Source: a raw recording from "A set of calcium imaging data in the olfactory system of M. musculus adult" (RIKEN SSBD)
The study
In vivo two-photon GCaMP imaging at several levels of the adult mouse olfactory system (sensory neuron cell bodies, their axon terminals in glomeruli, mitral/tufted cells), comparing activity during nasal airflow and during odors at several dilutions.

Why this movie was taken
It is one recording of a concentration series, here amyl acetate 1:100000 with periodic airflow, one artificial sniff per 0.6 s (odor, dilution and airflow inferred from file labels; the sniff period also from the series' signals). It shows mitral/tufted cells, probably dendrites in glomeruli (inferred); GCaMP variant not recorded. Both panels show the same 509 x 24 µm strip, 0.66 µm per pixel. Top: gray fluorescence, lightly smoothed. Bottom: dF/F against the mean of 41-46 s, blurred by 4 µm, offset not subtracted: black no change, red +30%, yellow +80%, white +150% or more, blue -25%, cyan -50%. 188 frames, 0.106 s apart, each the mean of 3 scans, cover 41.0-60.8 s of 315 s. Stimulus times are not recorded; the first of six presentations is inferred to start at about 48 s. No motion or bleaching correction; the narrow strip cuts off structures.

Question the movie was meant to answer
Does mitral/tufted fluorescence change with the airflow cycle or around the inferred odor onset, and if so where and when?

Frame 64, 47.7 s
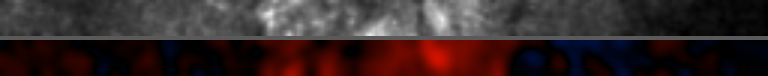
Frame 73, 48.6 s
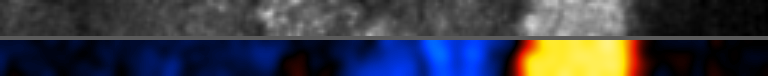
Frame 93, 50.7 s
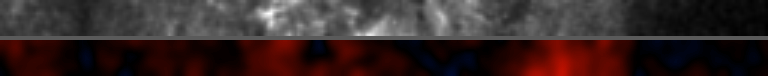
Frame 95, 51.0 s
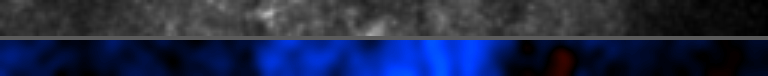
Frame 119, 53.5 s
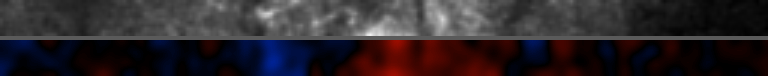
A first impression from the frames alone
Suppression of the middle glomerulus ends while the strongest responder is still highly active. In the frames, the middle dendrites lose their airflow peaks at 48.8 and 49.4-49.5 s, when both the right-hand and late-firing glomeruli are strongly excited. By 50.0 s they are back near ordinary peak levels, although the right-hand glomerulus is still near +89% and the late-firing one has dropped out. The loss is also graded: dendrites beyond the dark line, next to the strong responder, stay below their mean while the near side sits about at its mean. Known work links mitral/tufted suppression to lateral inhibition or to reduced glutamate input. Inference: strong activity in the adjacent right-hand glomerulus is not enough to hold the middle down. The suppression follows the joint or above-threshold odor state, the late-firing glomerulus, or an odor-induced drop in the middle's own sensory drive. An inhibition that fatigues within two sniffs is also possible.

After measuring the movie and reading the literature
Brief odor suppression lifts before neighbor falls silent
In one odor presentation in a mouse's smell centre, a middle patch of nerve-cell branches lost about half of its airflow rhythm for two artificial sniffs; on the third sniff one side recovered fully and the other mostly, while a strongly excited neighbor was still bright but receiving much less new drive.

What is missing comes first: the decisive tests, alignment of all six presentations and dilutions and a recording of sensory input, could not be run. Everything here rests on one presentation.

Each artificial sniff makes the middle dendrites brighten and fade, even without odor. At the inferred odor onset this rhythm shrinks on both sides of the dark line for 2 of 3 odor sniffs; 0 of 29 non-odor sniffs reach so low. Near-side peaks fall from 18.0% to 3.5 and 5.2%, then return to 18.8%; far-side peaks fall to -4.8 and -6.5%, then reach 9.8%. Sine fits to each sniff agree, so frame timing and three-scan averaging did not make it. Motion is below half a pixel, no middle pixel saturates, and neighbor light reaches only the margins.

Several measurements narrow the claim. Peaks shrink to 45-80% of their normal rise rather than vanish. The sides differ by a step at the dark line and may be separate glomeruli (inference). Only the near side recovers fully. The far side, next to the strong responder, is still low on sniff 3 and for about seven seconds, though spontaneous drift is possible. Background rhythm is slightly low in all three odor sniffs.

Brightness also overstates the right-hand glomerulus. Its new rise falls 1.56, 0.90, 0.36, the last within the non-odor range; yet decay alone would give 0.28-0.40 where 0.90 is seen. About 9-43% of its odor drive remains, with the observed decay favouring about 36%. Suppression proportional to that drive underpredicts the near side in 24 of 24 related settings, by 1.7 to 4.6 SD, so it is not excluded at the slowest decay, and it fits the far side. Any threshold or supralinear rule fits too. The late-firing glomerulus fits the timing, but its one strong odor-free event, at 61-64% of first-sniff odor drive, left the middle normal.

I favour falling odor at the nose crossing a threshold (about 60%). Odor itself, either neighbor above a threshold, or their sum remain possible; fatigue is not needed. Whether the middle loses glutamate or gains inhibition is unseen. Published dual imaging found calcium suppression nearly always paired with glutamate suppression (PMC8059884); suppression scaling with excitation (PMC11908152) and sparse, distance-independent inhibition (PMC6367436) are known. What is left is one unrepeated case. The source paper was not found.

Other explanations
1. Suppression linear in R's activity (about 12%). Against: the near side is above the linear prediction in 24 of 24 settings tried (3 floors x 4 decay constants x 2 R readouts; not independent, one sniff), by z 4.0-4.6 at 0.15 s, 3.4-4.0 at 0.2 s, 2.5-2.9 at 0.3 s, 1.7-1.9 at 0.45 s. For: at 0.45 s it is not excluded, and the far side, closest to R, fits at every decay constant (z at most 1.0). A supralinear indicator or inhibition would remove the misfit.
2. L suppresses the middle (about 20%; overlaps the best explanation). For: L's return to baseline predicts the near side within z -0.6. Against: in the one strong odor-free L event (42.2 s; 1 of 1) the middle peaked normally, 19% near and 16% far, although L's drive was 61-64% of odor sniff 1 and, at 0.45 s, equalled sniff 2 (0.66 vs 0.62), when the middle was suppressed.
3. Inhibition fatiguing after two sniffs (about 10%). For: near rise 0.21, 0.29, 0.41. Against: mean level is no less suppressed in sniff 2 (z -14.2 vs -11.2 near), and drive also falls.
4. Weaker airflow during odor as sole cause (about 5%). For: background rise low by 2-2.8 SD. Against: it is still low in sniff 3 when the near side is normal; R and L rise.
5. Motion, focus, saturation or light spread (under 3%). Against: checks.

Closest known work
Nearest opened: PMC8059884 (in parts). Glutamate and calcium in mitral/tufted tufts with inhaled odor; successive inhalations gave facilitating, adapting and suppressive glutamate changes, and suppressive calcium responses were nearly always accompanied by glutamate suppression. Same: suppression in mitral/tufted glomeruli, changing across sniffs. Left as new: release of one glomerulus's airflow rhythm while a neighbor is still above baseline, in one presentation; I saw no such comparison in the parts read.
PMC11908152 (in parts): suppression scales with population excitation over concentration; it cites Economo 2016, that excitation predicts how many glomeruli are suppressed but poorly how much. Same: odor-strength dependence. Differs: across concentrations, not sniff to sniff.
PMC6367436 (in parts): significant inhibition comes from about 5% of surrounding spots, at a rate constant with distance up to 1 mm. Same: an adjacent glomerulus need not inhibit. Differs: optogenetic spots, spike recordings.
PMC7335155 (abstract only): antagonism in sensory neurons; relevant to a receptor-level cause.
PMC4633092: not in the open collection.

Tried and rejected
Motion and frame duplication: rejected. Saturation making R's odor peaks too small: rejected, unsaturated R pixels (94%) give 3.29/3.27/1.88 vs 3.28/3.27/1.89 for all. Peak aliasing from three-scan averaging: rejected by sine fits. L's light filling in the near side: only the first 8 px. Non-odor correlation of the middle with neighbors: weak (r -0.02 to 0.26), so ordinary fluctuations do not support lateral inhibition by either neighbor. R's timing lead as cause: R leads in all three sniffs. L's half-rise in sniff 3 (-0.84 s) is a measurement failure on a flat trace and was ignored. Far-side deficit: p=0.0008 before/after uses serial sniffs of one trial; five-sniff means are 0.186-0.229 before and 0.122-0.150 after, but single pre-odor peaks reach 0.11 and single post-odor peaks 0.20, so slow spontaneous drift is not excluded.

